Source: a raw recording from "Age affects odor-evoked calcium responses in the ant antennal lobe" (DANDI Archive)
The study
The authors image odour responses in the antennal lobe of living clonal raider ants (Ooceraea biroi, clonal line B) and ask whether odour coding differs between ants about two weeks old (nurse-like) and about two months old (forager-like). Ants received five general odorants, two alarm pheromones or the paraffin oil solvent.

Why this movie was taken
It is one recording of many, a solvent control in a 61-day-old worker. GCaMP6s, brighter when calcium rises, is expressed in Orco-positive olfactory sensory neurons, whose axons end in the glomeruli. Two-photon imaging of the right antennal lobe; up is lateral, right is anterior. Top row: mean of 4 planes 25-70 µm deep; bottom row: mean of 4 planes 85-130 µm deep. Left: fluorescence, with contrast set separately for each row. Right: dF/F against the first 3 volumes (dark grey no change, brighter a rise, black a fall). 40 volumes, 1.21 s apart, 0 to 47.18 s; stimulus triggered from 2.4 to 7.4 s. Pixels are 0.385 µm. Only 8 of 33 planes are used, so glomeruli outside them are missed. Planes were aligned in x and y only; depth shifts can give flicker or bright and dark mottling, and bleaching was not corrected.

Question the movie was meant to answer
Does calcium in the sensory axons change when the solvent alone is delivered, and if so, when and where?

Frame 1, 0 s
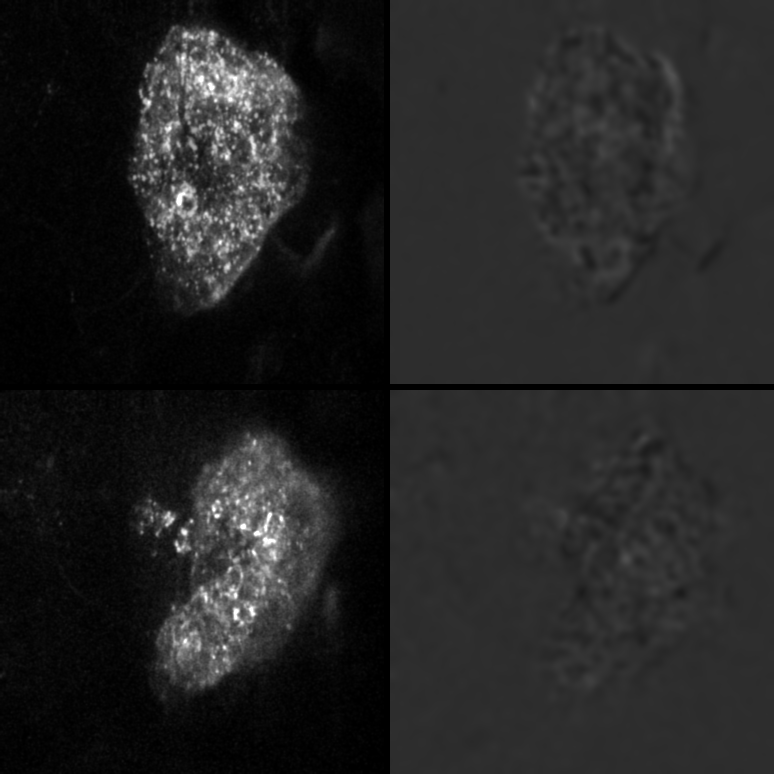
This is the right antennal lobe of a two-month-old clonal raider ant worker, the first relay for smell in her brain. Sensory neurons in the antenna carry odorant receptors paired with the co-receptor Orco, and their axons sort by receptor type into glomeruli, about 500 in this species according to other work. When an odorant opens the receptors, the neurons spike, calcium enters their terminals and transmitter is released onto projection neurons and local interneurons. GCaMP6s reports that presynaptic calcium, so second-order cells stay dark here.

The experiment will puff paraffin oil alone, asking whether solvent vapour, an airflow change or trace contamination excites any axons.

The axons are now at pre-stimulus rest. GCaMP6s fills the superficial neuropil with dense bright puncta, probably axon terminals and varicosities, and at depth it outlines a few ring-like profiles, perhaps axons wrapping glomerular cores, plus a small cluster posterior to the main lobe. This brightness mixes indicator level with resting calcium, so bright spots need not be active. No glomerulus-sized territory stands out in dF/F: only fine mottling and paired light-dark edges, suggesting slight tissue movement. This volume also helps define the baseline, so near-zero change is partly built in.

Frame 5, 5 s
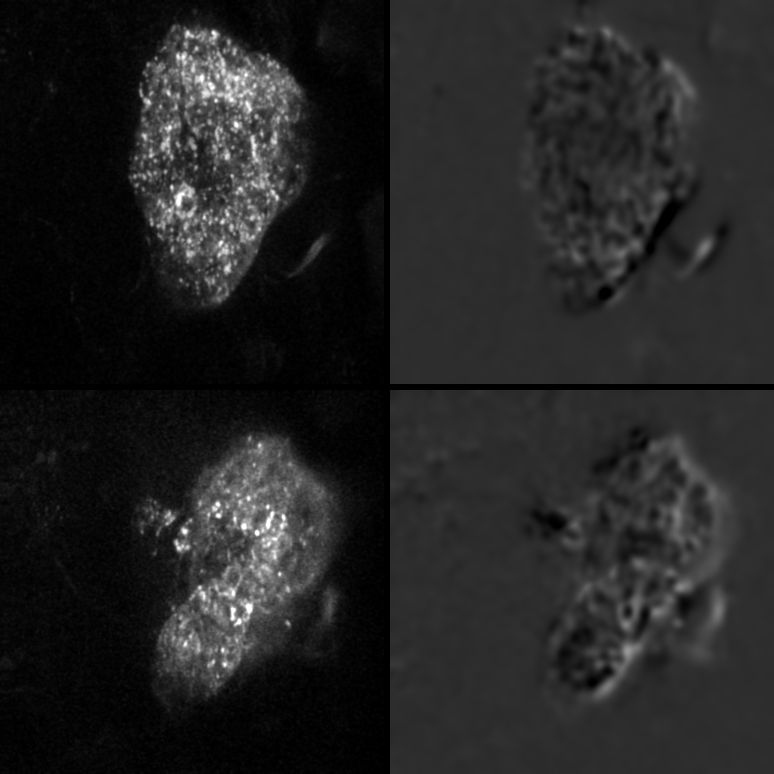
The lobe moves as the solvent stimulus begins, but its sensory axons show no convincing calcium response. Most of the neuropil stays near baseline through 2.4 s. By 3.6 s, and more strongly now, dF/F breaks into paired rises and falls along tissue borders: the deep lobe brightens along its anterior rim and the superficial lobe loses signal along its anteromedial edge. Some deep ring profiles change, and a forked process beside the superficial lobe now appears as a single strand, so the planes probably cut slightly different tissue.

The medial part of the deep lobe darkens over roughly a rounded territory. Reduced firing there is possible, but its bright anteromedial rim favours displacement. Muscle contraction or haemolymph pressure could shift the brain within the head. The timing fits a reaction to the puff, but a spontaneous movement would look the same.

One fall looks different. In the posterior cluster, a bright axon bundle on the side facing the lobe keeps its shape but is now about 17% below baseline, a decline already under way in the first three volumes. It began before the puff could act, so decay of earlier calcium is plausible, with slow drift or bleaching as alternatives. An odour-like response should fill a glomerulus-sized patch with increased signal; none does, although weak responses could be masked.

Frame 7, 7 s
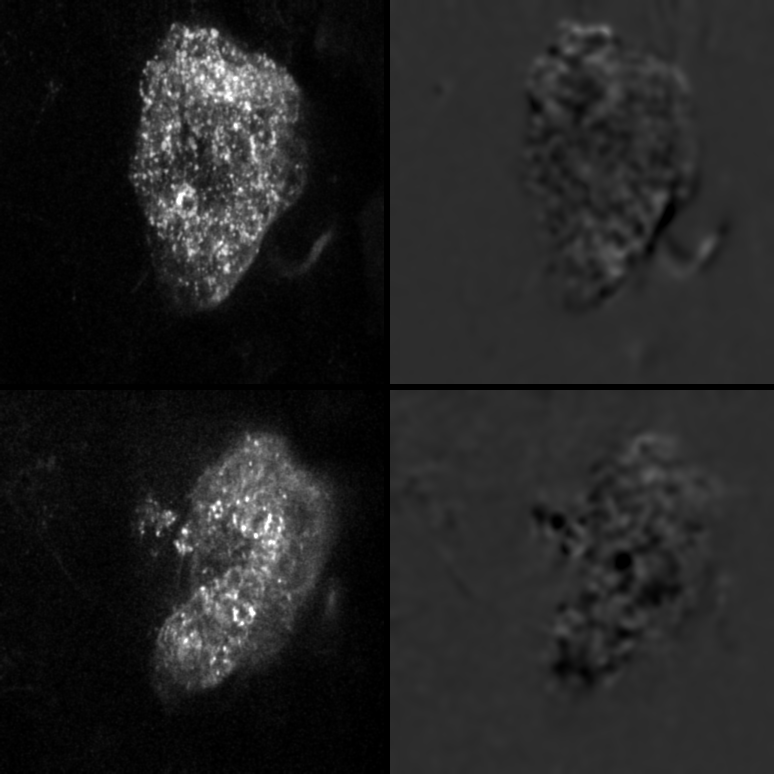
The lobe is partly settling back while solvent delivery continues, and its sensory axons still show no glomerulus-sized calcium rise. The bright anterior and medial rims of the deep lobe fade through 6 s and are nearly gone now, while the dark superficial anteromedial edge thins and the process beside it regains some of its hooked course. Border rises and falls shrinking together fit tissue relaxing toward its starting position. The dark medial territory also breaks up, leaving a patch near the medial tip, which weakens the case for a sustained fall in firing there.

Two falls do not recover. A compact dark spot has sharpened in the middle of the deep lobe, with a darker patch anterior to it; GABAergic inhibition of terminals could lower calcium locally, but bright varicosities leaving the planes could look the same. In the posterior cluster, the axon bundle facing the lobe has kept dimming as the lobe settles, to about 22% below baseline, with its outline still recognisable. That steady course does not follow the lobe's swing, so falling calcium in those axons is a fair reading, though slow drift remains possible. The faint rise at the lateral tip follows the lobe's edge, so it is probably movement.

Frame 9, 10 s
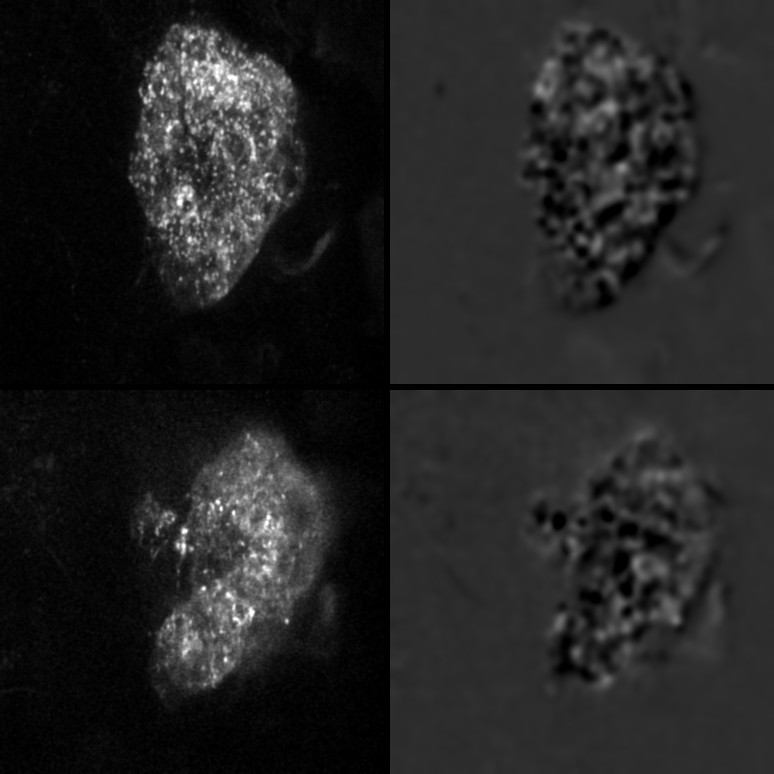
The lobe shifts abruptly about 2 s after the solvent trigger ends, and its sensory axons still give no convincing calcium response. Through 8 s the tissue kept settling: the deep medial dark patch faded and the compact mid-lobe spot shrank, yet the axon bundle in the posterior cluster stayed dark. By 10 s, coarse rises and falls pepper both depths at once. The superficial ring profile breaks up while a larger, fainter ring appears anterior to it, and the deep rings blur, so the planes probably now cut different axon terminals.

The mid-lobe dark spot, which never fully cleared, widens among several new ones in step with this shift, so displacement explains its growth better than GABAergic inhibition. A rounded rise just anterior to it is close to the shape expected of a glomerulus; an off-response is conceivable, but it lies among equally strong falls and needs to persist once the lobe settles. A delayed motor reaction or spontaneous movement could have shifted the brain.

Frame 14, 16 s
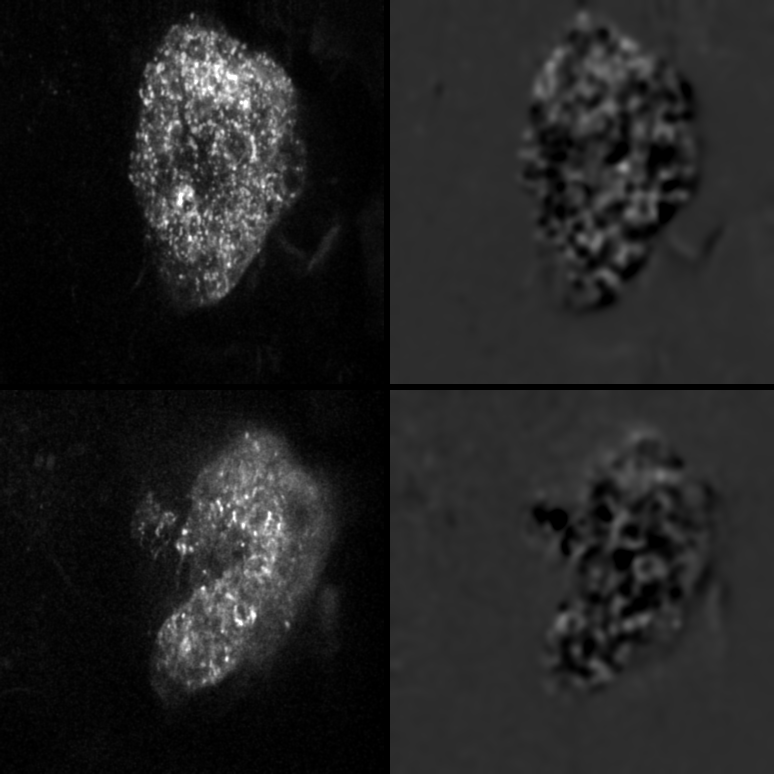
The lobe jumps back close to its starting position and then out again, and its sensory axons still give no convincing solvent response. By 11 s the mottling has collapsed at both depths. It returns in the superficial lobe at 12 s and in the deep lobe at 13 s, then persists to 16 s with many of the same spots. Calcium clearing and GCaMP6s decay would rarely erase so many rises and falls within one volume and then restore them, so intermittent muscle or haemolymph movement is likelier. The one-volume lag could mean uneven deformation, or a shift partway through a scan.

The possible off-response fails its test: the rounded rise vanishes when the lobe settles and returns with displacement, now as a ring around a darker core.

The posterior cluster behaves differently. At 11 and 12 s, with the deep lobe close to its starting anatomy, the axon bundle facing the lobe is roughly a third dimmer than at the outset. Lobe displacement does not explain that well; a real fall in those axons, perhaps calcium decaying from before the recording, is likelier, although independent drift of the cluster cannot be excluded.

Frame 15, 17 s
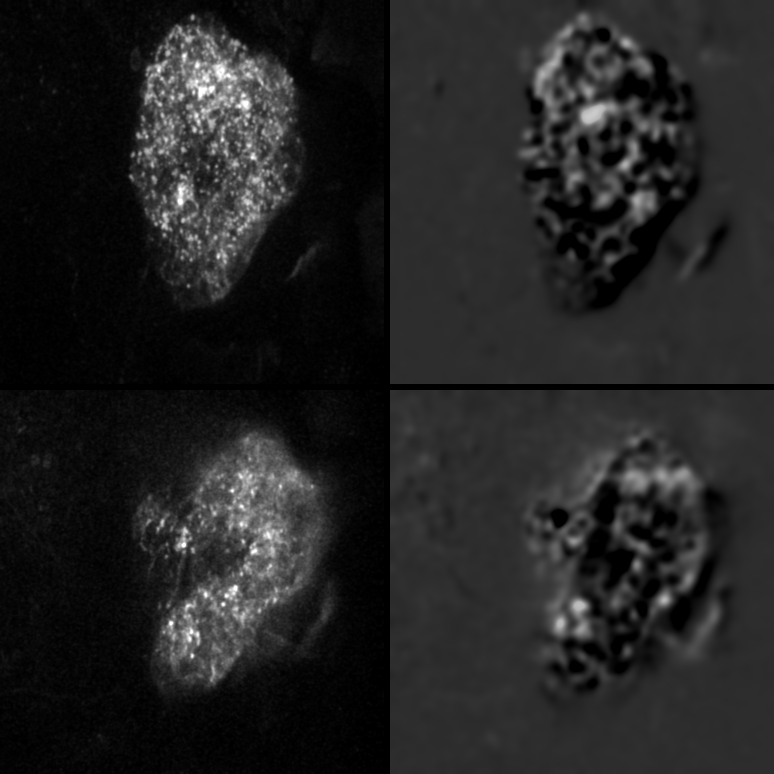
The lobe makes a larger shift, about 9.5 s after the solvent trigger ends, and this looks partly axial. The deep medial ring profile disappears, the central hollow widens, and fine axon-like strands beside the posterior cluster, faint since 13 s, stand out, as expected if the planes now cut different tissue. The process beside the superficial lobe loses its hook while a forked process becomes clearer beside the deep lobe, which would also fit a change in depth. That process had straightened at 11 s with the lobe near rest, then regained its hook while the lobe was displaced, so it moves partly on its own. The superficial anteromedial edge darkens broadly again, as in the first displacement.

The strongest compact rises so far appear now: one in the lateral half of the superficial lobe, and a group at the posterior margin of the deep lobe's medial part. The superficial one had shown more weakly at 10 s and from 12 to 15 s, and it dimmed at 11 and 16 s when the lobe moved nearer its starting position. Local terminal activity is conceivable, but this link to position favours bright varicosities entering the planes; persistence after settling would be the test.

New strands lift much of the posterior cluster's darkness in this one volume, so movement affects that signal too. A compact dark spot remains where the bright bundle faded, so a local fall in those axons is still possible.

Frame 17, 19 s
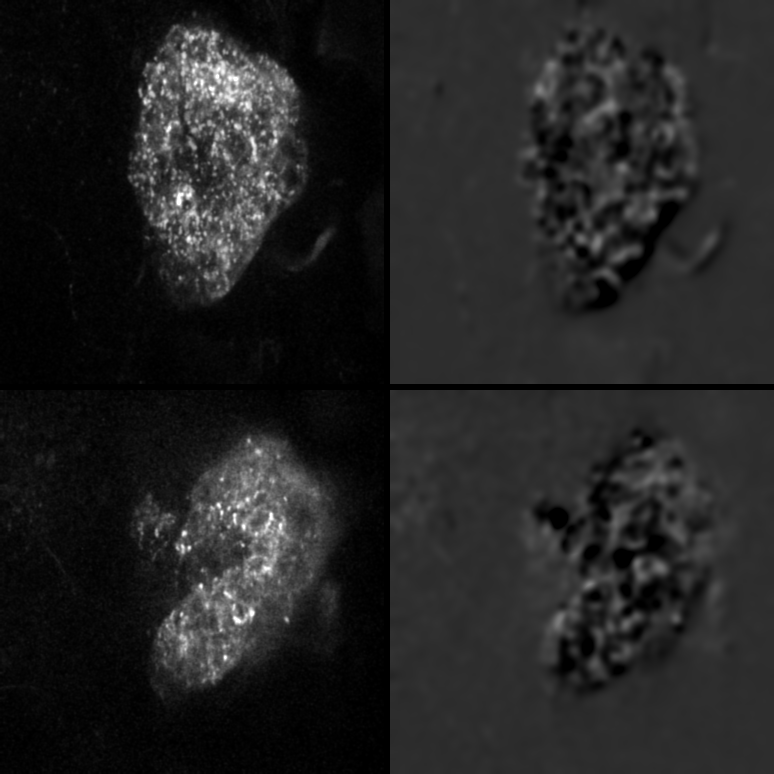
The lobe holds its displaced position for about one volume, then slides much of the way back by 19 s, and its sensory axons still show no convincing calcium response about 11.5 s after the solvent trigger ends. Landmarks at both depths return together: the deep ring profiles reappear, including the bright medial one, the process beside the superficial lobe regains its hook, and its counterpart beside the deep lobe fades to a blur. Lost anatomy returning in this way fits tissue that had moved out of the planes.

The compact rises fail the persistence test. The superficial lateral one holds through 18 s, then collapses to a faint streak as the lobe settles. The deep posterior-margin group starts fading at 18 s and is gone by 19 s. GCaMP6s decay could take this long, but the matching return of anatomy favours varicosities leaving the planes.

Recovery is incomplete: the superficial anteromedial edge stays dark, while a thin unlabelled cleft in the lateral half, perhaps a trachea or glial boundary, comes back into view. The posterior cluster darkens again on the side facing the lobe, where its bright axon bundle faded, rather than across its whole extent.

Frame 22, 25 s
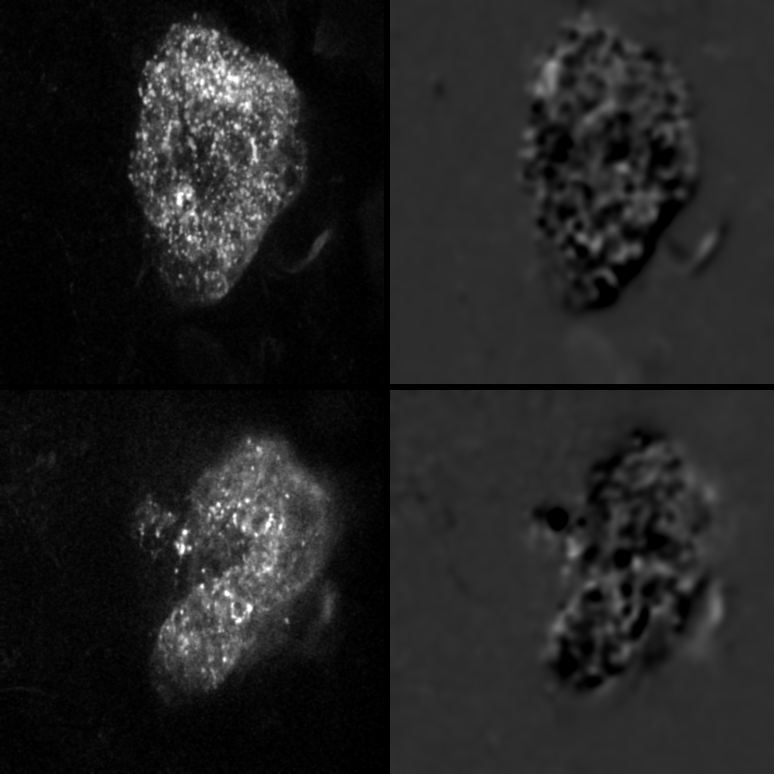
The antennal lobe now rocks back and forth almost volume by volume, and its sensory axons still show no glomerulus-sized calcium rise up to 18 s after the solvent trigger ends. At 21 and 23 s the process beside the superficial lobe loses its hook while its deep counterpart brightens; at 22 and 24 s the hook returns and the deep process fades. This opposite change fits movement in depth, at least of the process, and in these volumes it keeps step with small swings of the lobe. Heartbeat, haemolymph pumping or muscle contraction could drive it, but one volume every 1.21 s may alias a faster rhythm.

The compact mid-lobe and posterior-cluster dark spots persist through the rocking, so a lasting offset, bleaching or a sustained calcium fall could contribute.

One small rise deserves watching: puncta between the posterior cluster and the deep lobe brighten from 23 s and stay about 40 to 55% above baseline through 25 s, whichever way the lobe rocks. Rocking alone does not explain that, so local terminal activity and slow drift are both open. Its lateness and small extent argue against a simple solvent response.

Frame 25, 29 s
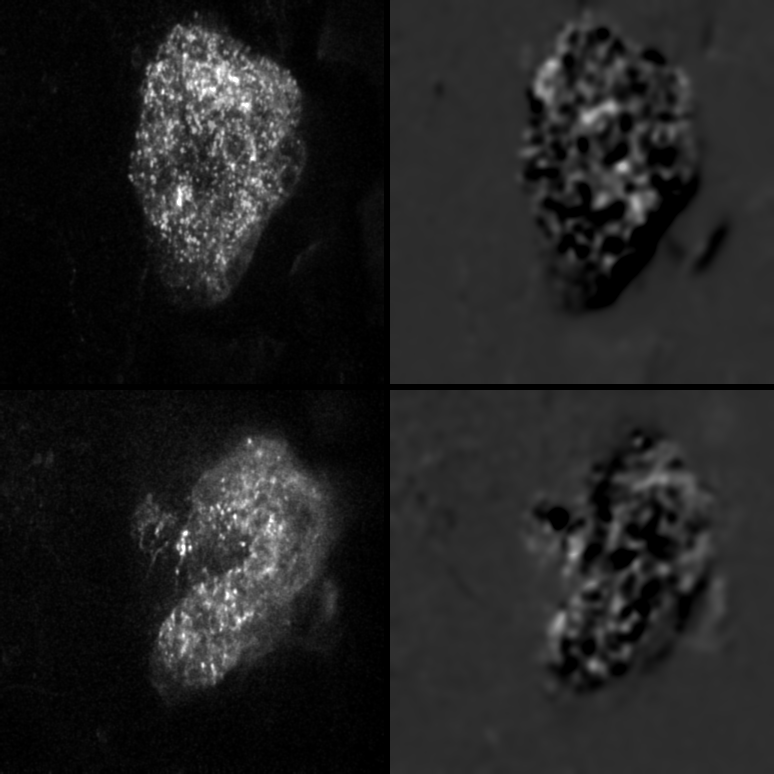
The lobe rocks back toward rest at 27 s, then swings out in a larger shift by 29 s, and about 22 s after the solvent trigger ends its sensory axons still show no convincing calcium response. At 29 s the deep ring profiles vanish, the central hollow widens and fine strands show beside the posterior cluster, much as at 17 s. Rises return with this anatomy in the lateral half of the superficial lobe and along the deep medial part's posterior margin, so varicosities re-entering the planes explain them better than repeated firing.

The simple exchange of one process between depths now looks incomplete: it fades superficially at 29 s, yet its deep counterpart also blurs after being sharp at 28 s. It may lie in the unsampled gap, or the lobe may tilt.

A dark patch at the deep anterior border is widest at 27 s and halves by 28 s; a smaller version showed at 24 s, also near rest. Its coupling to position favours an offset of the tissue over sustained inhibition. The puncta beside the posterior cluster stay about 40 to 65% above baseline throughout, so rocking alone does not explain them; slow drift or local ongoing activity remains possible.

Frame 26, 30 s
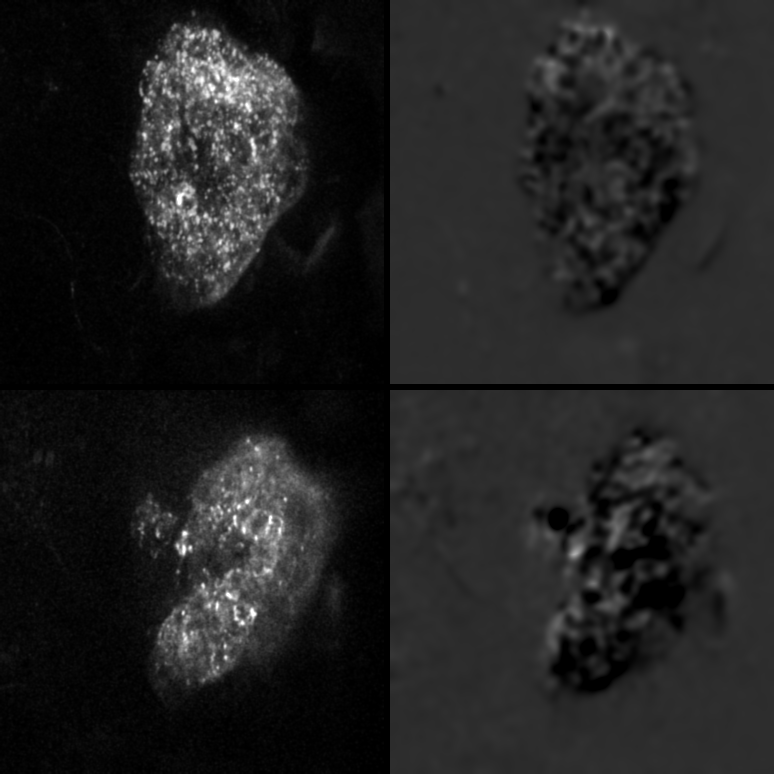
The lobe snaps back toward rest within one volume, and its sensory axons still show no glomerulus-sized calcium rise about 23 s after the solvent trigger ends. In the superficial lobe the ring profile, the unlabelled cleft and the hooked process return together, while the lateral rises and most of the dark anteromedial edge collapse. At depth, both ring profiles reappear and the strands beside the posterior cluster vanish. Anatomy and dF/F reversing together again favour axon varicosities moving through the planes over changes in firing.

The deep lobe recovers less well, keeping strong dark patches in its middle and near its anterior border. The anterior patch deepens again as the lobe settles, as at 27 s, perhaps because the rest position has drifted. Bleaching or locally reduced calcium could add to this.

The posterior cluster's dark spot and the bright puncta beside it persist through this swing, so their causes remain unresolved.

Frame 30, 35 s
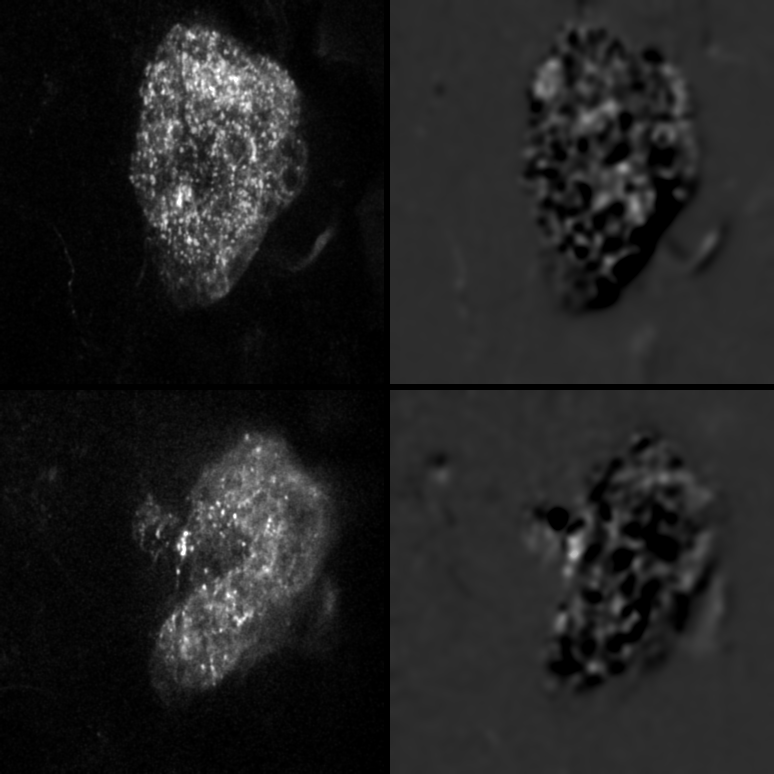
The lobe keeps rocking, but its shallow and deep parts now move out of step, and its sensory axons still give no convincing solvent response about 28 s after the trigger ends. The superficial lobe swings out by 31 s, while the deep medial ring profile breaks up only by 33 s; at 34 s the superficial lobe partly settles while the deep lobe stays displaced. This again fits uneven deformation, or movement during the scan through depth.

At 35 s, axons again outline rounded hollows at the superficial anterior margin, probably glomerular edges brought into these planes, as in most displaced volumes since 10 s. A compact rise near the lateral posterior border approaches glomerular size, but it too has accompanied nearly every displacement since 10 s: it was absent at 30 s, weakens at 34 s and returns at 35 s with the dark anteromedial edge, so displacement is likelier than odour-evoked calcium.

The deep anterior dark patch stays strong through 34 s and eases only at 35 s, fitting a drifted position, although a local calcium fall is not excluded. The posterior cluster's dark spot and neighbouring bright puncta persist; the puncta now stand about 70% above baseline, so their rise is growing.

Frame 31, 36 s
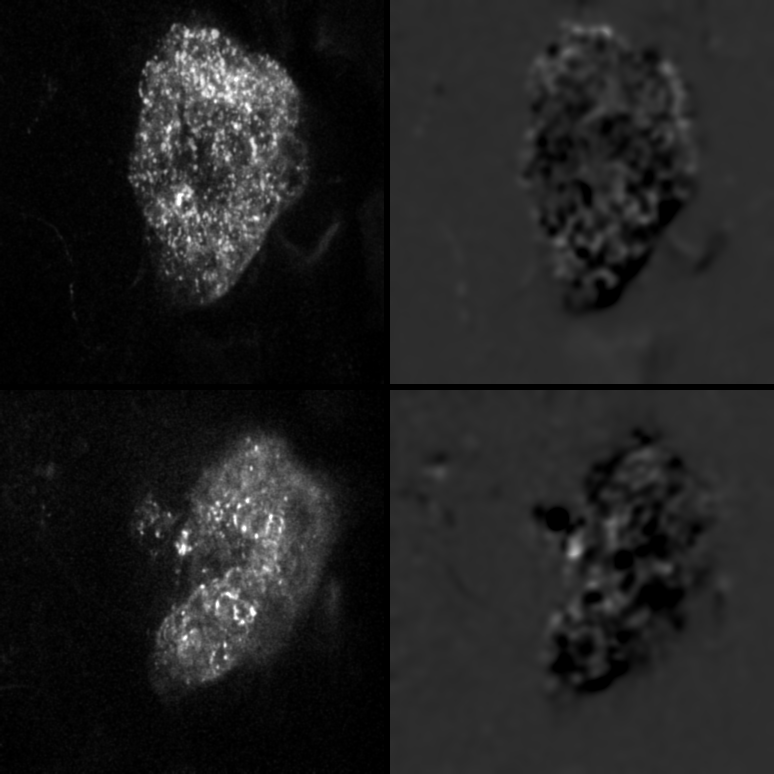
The lobe snaps back toward rest at both depths within one volume, and about 29 s after the solvent trigger ends its sensory axons still show no convincing calcium response. The compact rise near the superficial lateral posterior border vanishes as the cleft and hooked process return and the hollows at the anterior margin fade. GCaMP6s decay could dim one patch this quickly, but would not restore anatomy, so axon varicosities leaving the planes explain it better. At depth, the medial and mid-lobe ring profiles reappear together.

The return is incomplete. The superficial anteromedial edge stays dark, much of the remaining superficial neuropil sits slightly below baseline, and thin rises line its lateral and anterior borders, fitting a shifted rest position, perhaps with bleaching. The deep anterior dark patch re-forms on settling, as at 27 and 30 s, which favours such an offset over inhibition.

The posterior cluster now gives a better test, because the deep lobe again closely resembles its position at 7 s. The axon bundle facing the lobe is still about 40% dimmer than it was then, and the neighbouring puncta stay about 65% above baseline. Real opposite changes in these two axon groups therefore look likelier than the lobe's swings, though slow drift of this small region is not excluded.

